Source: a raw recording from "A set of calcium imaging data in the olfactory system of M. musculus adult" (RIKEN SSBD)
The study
In vivo two-photon GCaMP imaging at several levels of the adult mouse olfactory system (sensory neurons, their axon terminals, mitral/tufted cells), comparing activity during nasal airflow and during odors at several dilutions.

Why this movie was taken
It is one trial of a concentration series with acetophenone and guaiacol mixtures and blanks. A tracheotomized mouse receives artificial sniffing (one cycle per 0.6 s, inferred). GCaMP3 is in mitral/tufted cells; the structures are inferred to be dendrites in glomeruli. Odor: a mixture containing guaiacol, 1:900 (from the file label; proportions unknown). Odor onset is not recorded; about 55 s is inferred from signal timing in sampled trials of the series, and offset is unknown. Both panels show the same 509 x 24 µm strip (0.66 µm per displayed pixel). Top: fluorescence, lightly smoothed. Bottom: dF/F against the 48-53 s mean, blurred by 4 µm: black no change, red +30%, yellow +80%, white +150% or more, blue -25%, cyan -50%. The 207 frames, 0.106 s apart, each average 3 scans and cover 48.0-69.8 s of a 73 s recording. Motion, bleaching and detector offset are uncorrected; the strip shows only a thin slice of each structure.

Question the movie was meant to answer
Does mitral/tufted calcium change along this strip around odor delivery, and if so where, when and in which direction?

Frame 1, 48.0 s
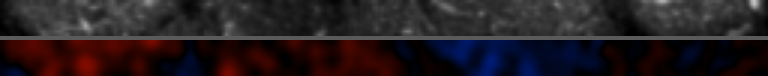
The strip crosses the olfactory bulb's input layer, where mitral and tufted cells spread their apical dendrites into glomeruli. In the mouse, each glomerulus gathers axons from sensory neurons expressing one odorant receptor. Those axons release glutamate onto the tufts, while periglomerular and other local interneurons inhibit both sides of the synapse. GCaMP3 reports calcium entering the tufts through synaptic receptors and voltage-gated channels, so it follows excitation with a lag and shows inhibition only as a loss of ongoing calcium. The trial asks how a guaiacol-containing mixture alters this activity while artificial sniffing continues. Sensory neurons in mice also respond to airflow itself, so the pre-odor state need not be silent.

The tufts are now in that pre-odor state, about 7 s before the inferred onset. Finely textured neuropil patches, separated by darker gaps, are probably glomeruli cut by the strip. Their calcium is uneven: tufts in the patch near one end and in the dim neuropil beside it sit modestly above their 48-53 s average, a brighter patch further along sits below its own, and the far patch is near zero. Glomeruli caught at different phases of the 0.6 s sniff cycle could explain this, as could slower spontaneous activity or tissue motion; one frame cannot decide.

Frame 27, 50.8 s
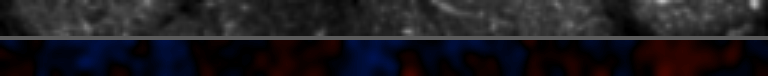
The tufts are still in their pre-odor state, and their calcium is rising and falling together once per artificial sniff rather than holding steady. Each territory swings by roughly 4-7% either side of baseline about every 0.6 s, so nearly all the strip is raised at 48.4 and 50.3 s and nearly all lowered at 49.4 s. The territories are almost in step: far-patch tufts peak first and first-patch tufts last, but the whole spread is only about 0.07 s. The mixed frames at 48.0 and 50.8 s catch this short lag on the flanks of the cycle.

Airflow probably drives sensory axons mechanically each cycle; in other work, airflow alone excites about half of all glomeruli, to differing degrees (PMC13116878). Different receptor inputs or local inhibition could set the small lag. The tufts hardly shift sideways with the rhythm, which argues against lateral motion as its cause, but rhythmic axial motion could mimic part of the swing. No sustained change has appeared.

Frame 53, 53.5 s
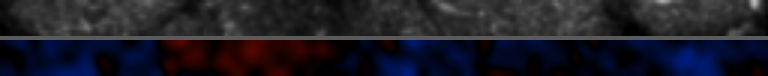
The tufts remain in their pre-odor state, and their calcium keeps following every artificial sniff, with peaks and troughs about 0.6 s apart. Calcium is low across nearly the whole strip at 51.2 s and 53.1 s and rises broadly at 51.5 and 52.1 s, on successive cycles. This regularity supports airflow-driven excitation through sensory axons, though movement locked to the artificial sniff is not fully excluded.

On one cycle the dim neuropil beside the first patch rises more than usual, to about +13% at 53.3 s, and is still faintly raised at 53.5 s while most other tufts, including the far patch, are falling. These dim tufts may have received a stronger sniff input or fired spontaneously. Their low resting fluorescence also magnifies noise in dF/F, and the same territory makes rises of similar size before stimulus time in the no-odor trial. One brief rise before the inferred onset is therefore not evidence of an odor response.

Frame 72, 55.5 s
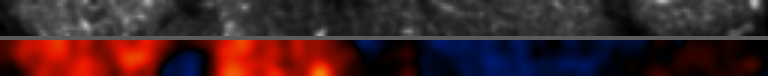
Tufts in two neighbouring regions have abruptly taken up calcium, the first change clearly larger than the pre-odor swings. Until 55.4 s the strip only alternated between modestly raised and lowered states. At 55.5 s the first patch and the dim neuropil beyond the gap beside it have risen by about 25%, reaching roughly 40% in places. At 54.9 s, one sniff earlier and so at a similar phase, the first patch was lowered, so the ordinary airflow rhythm does not explain the jump.

The two regions need not share a cause. In the no-odor trial the first patch makes a comparable or larger jump at about the same stage, so its rise may report the switching of the air stream or trace odor in the line. The dim neuropil makes no such jump there, so sensory axons tuned to the mixture are probably releasing glutamate onto its tufts. The gap stays slightly lowered, which suggests two separately driven glomeruli and argues against a uniform brightness shift. Central tufts are lowered within their earlier range, so inhibition is unproven; far tufts are only faintly raised. Whether the rise lasts is still open.

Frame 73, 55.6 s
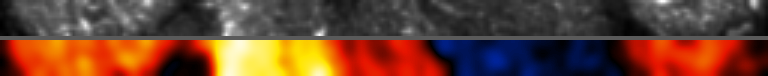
Odor-evoked excitation is growing fast and reaching more tufts. Within one 0.1 s frame, tufts in the dim neuropil beyond the gap climb from about +25% to about +100%, and to +130% along the edge beside the gap, while the first patch nearly doubles its rise to about +45%. The dim neuropil also brightens visibly in raw fluorescence, so its low baseline exaggerates the rise but does not create it. Sensory axons there are probably firing in a synchronized volley, with tuft depolarization opening voltage-gated calcium channels.

Far-patch tufts now join at about +35%, one frame behind the first regions. Their receptor input may be weaker or slower to reach threshold. Tufts bordering the dim neuropil also rise, to about +25%, perhaps as a separate glomerulus, though out-of-focus light could contribute. Central tufts beyond them stay modestly lowered and the gap near baseline, so excitation is selective rather than a uniform brightness shift. Lateral inhibition could hold these central tufts down, but they remain within their pre-odor range.

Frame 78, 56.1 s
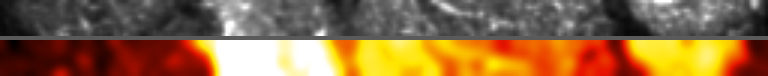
Odor-evoked excitation is spreading in a second wave, while the first patch is already letting go. Its tufts reach about +48% at 55.7 s, then fall to about +12% by 56.1 s. The no-odor trial contains a similar brief rise and fall in this patch, so this first transient may reflect air-stream switching rather than odor drive that is quickly lost. The dim neuropil keeps climbing until much of it reaches the +150% display ceiling, so further growth there would be hidden.

The central tufts behave as two groups. Those beside the dim neuropil joined within the first sniff, reaching about +50% by 55.8 s and about +87% at 56.1 s. Those beyond a sharp oblique border stay lowered through 55.9 s, turn positive at 56.0 s and reach about +50% by 56.1 s, with fine dendrite-like processes brightening in raw fluorescence. Their earlier dip was therefore not lasting inhibition. Far tufts pause near +50-55%, then step to about +80-87%. The second jumps come roughly one sniff after the first surge, so another inhalation probably delivered enough odor to recruit weaker inputs. Early inhibition giving way is another possibility. Adjacent groups starting a sniff apart probably belong to different glomeruli.

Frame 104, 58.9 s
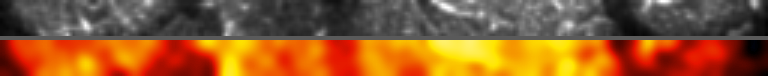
Odor-evoked excitation is shifting between glomerular territories while each sniff modulates all of them. Tufts in the dim neuropil stay near the display ceiling until about 56.8 s, then decline over successive sniffs to about +55% at the 58.9 s trough, dimming in raw fluorescence too. Far-tuft peaks fall from about +87% to about +55%. The central group beyond the oblique border instead builds to about +115% by 57.4 s and holds it at each peak, while the group beside the dim neuropil holds peaks near +90-95%; 58.9 s catches both in a sniff trough.

The changes in successive peaks cannot be sniff phase alone. Receptor adaptation or GABAergic inhibition of axon terminals may be curbing the dim neuropil. Its decline is already steeper here than with the 1:2700 mixture, which fits an adaptation that grows with concentration; in other work, stronger odor converts many sustained glutamate responses into adapting ones (PMC8059884).

First-patch tufts rebuild from their early fall, with peaks growing from about +34% to +50% by 57.6 s. In the no-odor trial they sit about 10% below baseline at this stage, so this later excitation is odor-evoked. They now peak near the other territories' troughs, whereas before odor they were nearly in step.

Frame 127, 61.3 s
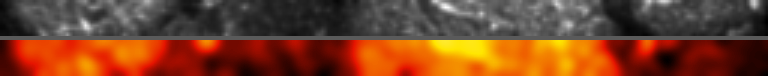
The glomeruli are now separating by how long they hold their excitation while each keeps following the sniff. At matching phases two sniffs apart (58.9, 60.1 and 61.3 s), tufts in the dim neuropil fall from about +55% to +35% and then roughly +13%. The central group beyond the oblique border returns to about +105-110% on every peak and its neighbour to about +80-85%, with troughs becoming somewhat lower.

First-patch tufts peak near +45-50% close to the central tufts' troughs and drop to about +25-30% as those rise. This offset is new. Before odor all territories peaked within 0.07 s of each other, but during odor the first patch peaks about 0.1 s later on the sniff clock and the others about 0.1 s earlier, leaving them 0.2-0.3 s apart. The no-odor trial shows no comparable shift. Odor drive therefore appears to move each glomerulus's timing relative to airflow, with receptor kinetics, odor arrival or local inhibition as possible causes. Far tufts follow the early phase, with troughs sinking toward baseline.

Such selective decay suggests receptor adaptation or presynaptic GABAergic inhibition. Odor removal alone is unlikely, because the central tufts are still strongly driven on every sniff.

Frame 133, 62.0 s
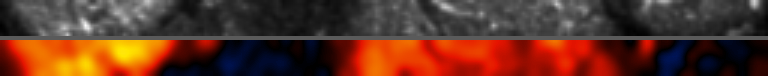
Most tufts are now losing their odor drive together, apart from a transient surge in the first patch. The central groups peak once more at 61.5 s, at about +80% and +66% instead of the previous +107% and +79%, then fall to about +27% and +43% by 62.0 s, below their earlier troughs. Far tufts reach only +27% and return to baseline. First-patch tufts instead jump from about +45% to +67% at 61.6-61.8 s, brightening in raw fluorescence, before easing to +55%.

The mixture is probably being switched off. The no-odor trial shows two brief first-patch surges, 6.1 s apart, and here the first-patch jumps at 55.5 and 61.6 s are separated by the same interval. The late surge therefore more likely reports air-stream switching than strengthening odor drive, and the loss of central excitation fits odor clearing from the epithelium. Because stimulus times are not recorded, this remains an inference.

The dim neuropil had already lost nearly all its excess calcium before this moment and now sits at baseline, so its decline began as adaptation or inhibition during odor. Small dips there and in parts of the far patch remain within pre-odor swings.

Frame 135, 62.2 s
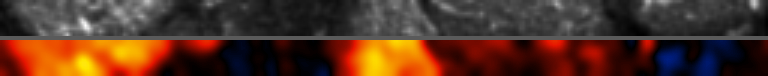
The two central groups part company as odor drive falls away. The group beside the dim neuropil regains calcium, from about +43% to +63% within 0.2 s, while tufts across the oblique border keep falling, from about +27% to +11%. The border follows a dark seam in the raw neuropil, and these groups had also begun responding a sniff apart, so two adjacent glomeruli with different receptor inputs are the likeliest reading.

The rising group may be answering a new inhalation that still carries odor, or prolonging activity that outlasts it. Its neighbour has lost about half its remaining calcium every 0.2 s since its last peak at 61.5 s, without the next sniff reviving it. A smooth decline of this kind fits input being withdrawn, probably by odor clearance, followed by calcium and indicator decay. The tuft structure does not shift sideways, so a lateral movement does not explain the contrast.

First-patch tufts stay near +50% as their surge fades. The dim neuropil hovers around baseline, while parts of the far patch dip slightly further, still not clear inhibition.

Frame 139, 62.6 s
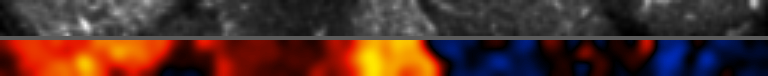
Tufts in the dim neuropil have fired again as a unit, so their decay to baseline was not a lasting silence. They drift to about -5% by 62.5 s, then rise to about +12% across nearly the whole territory within one frame, with slight brightening in raw fluorescence along one edge. The rise comes about 1 s after the probable end of odor. Such abrupt recruitment probably reflects a new inhalation driving their shared sensory input. It is far weaker than the odor surge and no larger than their isolated rise at 53.3 s, so residual odor, recovery from adaptation and the airflow response alone all remain possible.

The two central groups diverge further. The one beside the dim neuropil holds about +60-65%, with almost no dip across most of a sniff cycle, so its calcium is now sustained rather than pulsed by each sniff. Its neighbour settles slightly below baseline, most clearly near their border. Lateral inhibition could contribute, but this dip and the far patch's remain within pre-odor swings. First-patch tufts ease to about +40% after a small peak at 62.4 s, so their rhythm continues as their surge fades.

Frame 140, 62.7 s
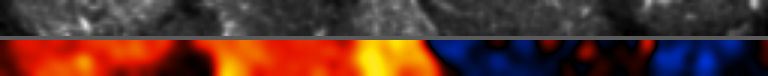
Tufts in the dim neuropil are turning their weak recruitment into a strong, synchronized one. Within a frame they climb from about +12% to +40% across the whole territory, with the edge beside the gap reaching about +55% and raw fluorescence brightening too. This exceeds the largest pre-odor rise, so the ordinary airflow response does not explain it.

The near-simultaneous rise suggests shared sensory input pushing the tufts past a threshold. In slice work, external tufted cell bursts and dendritic coupling can recruit a whole glomerulus this way. A chance burst is less likely here, because this territory also reawakens at 62.2 s with the 1:2700 guaiacol mixture and at 62.7 s with the 1:300 acetophenone mixture, but not in the no-odor trial. A response released as odor concentration falls fits better: sensory neurons may be recovering from strong adaptation, or inhibition may be lifting while some odor remains.

First-patch tufts stay near +35%, the gap near baseline, and the central group beside the dim neuropil near +70%. Its neighbour and parts of the far patch remain slightly lowered, so the recruitment is local, which argues against a uniform brightness shift.

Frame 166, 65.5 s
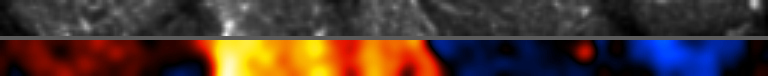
Tufts in the dim neuropil have re-entered strong excitation that grows sniff by sniff, so their earlier decay was a pause rather than the end of activity. Successive peaks climb from about +47% at 62.8 s to +81%, +99%, +108%, +112% by 65.1 s, with troughs between them rising from +25% to about +75%; 63.1, 63.7 and 65.5 s are such troughs. The gap-side edge reaches the display ceiling and bright processes appear in raw fluorescence. Because odor probably ended near 61.6 s, this looks like an off-response carried on airflow, through recovery of adapted sensory neurons still holding or receiving odor, or release from presynaptic inhibition.

First-patch tufts fall from about +35-40% to +11%, so their drive is waning. The central group beside the dim neuropil declines slowly from +70% to +50% with little sniff modulation, while its neighbour stays just below baseline, so the sharp split is a lasting divergence rather than a phase lag.

Far-patch tufts sink to about -20%, and their sniff swing almost disappears. At this stage the no-odor trial shows only a few percent loss and keeps its swing, so general bleaching does not explain the deficit. Reduced airflow-driven input or inhibition is likely; in other work, suppressed mitral/tufted calcium usually accompanies reduced glutamate input (PMC8059884).

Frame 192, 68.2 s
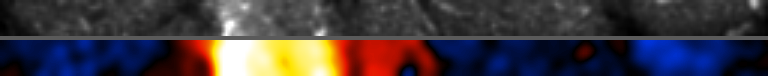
Tufts in the dim neuropil have settled into a high, sniff-modulated plateau while the other excited glomeruli let go. From 65.8 s every sniff lifts them to about +117-123%, and they ease to about +75-85% between peaks, with 68.2 s catching a peak. The gap-side edge repeatedly reaches the display ceiling, and its processes stay bright in raw fluorescence. Pulsing on each 0.6 s cycle means airflow still times their input, several seconds after odor probably ended. Odor retained in the mucus acting on a high-affinity receptor, or slowly deactivating sensory neurons, could maintain it.

The central group beside it drops from about +50% to +20-25%, and first-patch tufts slip from about +10% to roughly -7%. Their drive is therefore fading beyond the sniff rhythm, probably through odor clearance and adaptation. The first patch is now no lower than in the no-odor trial at this stage, so its small deficit needs no inhibition.

Far-patch tufts stay near -15 to -20% without deepening further, with only a small remnant of their sniff swing. Their fine structure still matches its pre-odor pattern, which argues against a large axial shift, so reduced input or sustained inhibition remains the better reading.

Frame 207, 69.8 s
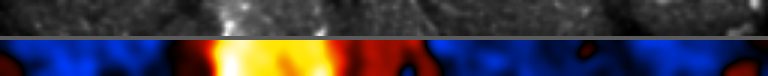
The glomeruli end the sampled period in opposite states: one remains strongly excited while its neighbours lose drive or sit below their pre-odor calcium. Tufts in the dim neuropil keep pulsing between about +85% and +120% on every sniff, with equal troughs at 68.5, 69.2 and 69.7 s and no sign of decline. Airflow therefore probably still times sensory input to them, about 8 s after the probable end of odor.

The central group beside it fades to about +27% at its 68.5 s peak and +18% at 69.7 s, so its prolonged activity is nearly spent. First-patch tufts drift to about -15%. Tufts in this patch reach similar lows in the no-odor trial, so the undershoot is not evidence of odor-evoked inhibition and may include bleaching or a slow baseline change; the other central group's mild lowering is also small.

The far patch is different. It stays near -11 to -18%, against about -5% without odor, and its sniff swing, though slightly recovered, remains well below its pre-odor size. A similar, deeper deficit follows the 1:2700 guaiacol mixture but neither acetophenone mixture. This glomerulus has probably lost airflow-driven input or is held down by inhibition after the guaiacol mixture; the calcium signal alone cannot separate these.

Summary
Mitral and tufted cells receive glutamate from sensory axons in glomeruli, each typically devoted to one odorant receptor, while local interneurons restrain both sides of the synapse. Before odor, GCaMP3 showed all tuft territories rising and falling together with the 0.6 s sniff, within 0.07 s of each other. At 55.5-55.6 s the first patch, dim neuropil, far patch and the central group beside the dim neuropil rose; the other central group joined at 56.0-56.1 s, about one sniff later. The first patch's opening jump also occurs without odor and probably reflects air-stream switching. During odor the dim neuropil declined from the display ceiling to baseline while central tufts kept firing on each sniff. A second first-patch surge at 61.6-61.8 s, matched by one in the no-odor trial, probably marks odor removal, after which one central group collapsed within about 1 s and the other faded over 7 s. The dim neuropil reignited at 62.6-62.7 s and grew sniff by sniff to peaks near +120%. The far patch sank to about -20% and nearly lost its sniff rhythm. Receptor adaptation, presynaptic inhibition and odor clearance could all shape these courses, but the movie does not separate them.

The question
Largely answered. Calcium rises in all the main tuft territories between 55.5 and 56.1 s, far beyond the pre-odor swings; the gap stays near baseline at 55.6 s and later reaches about +40%. In the no-odor trial the dim neuropil, far patch and late central group lack these surges, so theirs are stimulus-evoked. The first patch's brief surges at 55.5 and 61.6 s are not odor-specific, although its excitation between them is. Late directions differ: the dim neuropil is strongly raised, one central group is fading, and the far patch is lowered. The far deficit exceeds that in the no-odor trial and recurs with the other guaiacol dilution, so suppression or lost input is likely; the first patch's final dip is not distinguishable from no odor. Onset near 55.5 s and offset near 61.6 s are inferred, absolute latency cannot be measured, and each condition is represented by one trial in one mouse.

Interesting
First, the dim neuropil falls silent during odor, then reignites about 1 s after its probable end. It also reignites after the 1:2700 guaiacol mixture (62.2 s) and the 1:300 acetophenone mixture (62.7 s), but only near 69 s after 1:100 acetophenone and not without odor. Recovery of strongly adapted, high-affinity sensory neurons as odor clears is a plausible cause; release from inhibition is another. I am confident of the event and moderately of a concentration-dependent delay. Record odor timing, repeat trials, image axon terminals alongside tufts and block GABA-B receptors.

Second, odor shifts sniff timing in opposite directions: first-patch tufts peak about 0.1 s later than before odor and the others about 0.1 s earlier, so near-synchrony becomes a 0.2-0.3 s offset. The other guaiacol dilution repeats this and the no-odor trial does not. I am fairly confident of the shift, less of its cause. Record airflow, vary sniff rate, and image sensory axons to see whether the shift is inherited.

Third, adjacent central groups meet at a sharp border yet differ from the start: one responds a sniff earlier and outlasts odor with little sniff modulation, while the other pulses strongly and stops as odor ends. They are probably neighbouring glomeruli with different receptor inputs. I am confident of the split, less of its cause. Map the glomeruli in volume, present acetophenone and guaiacol separately, and silence local interneurons.

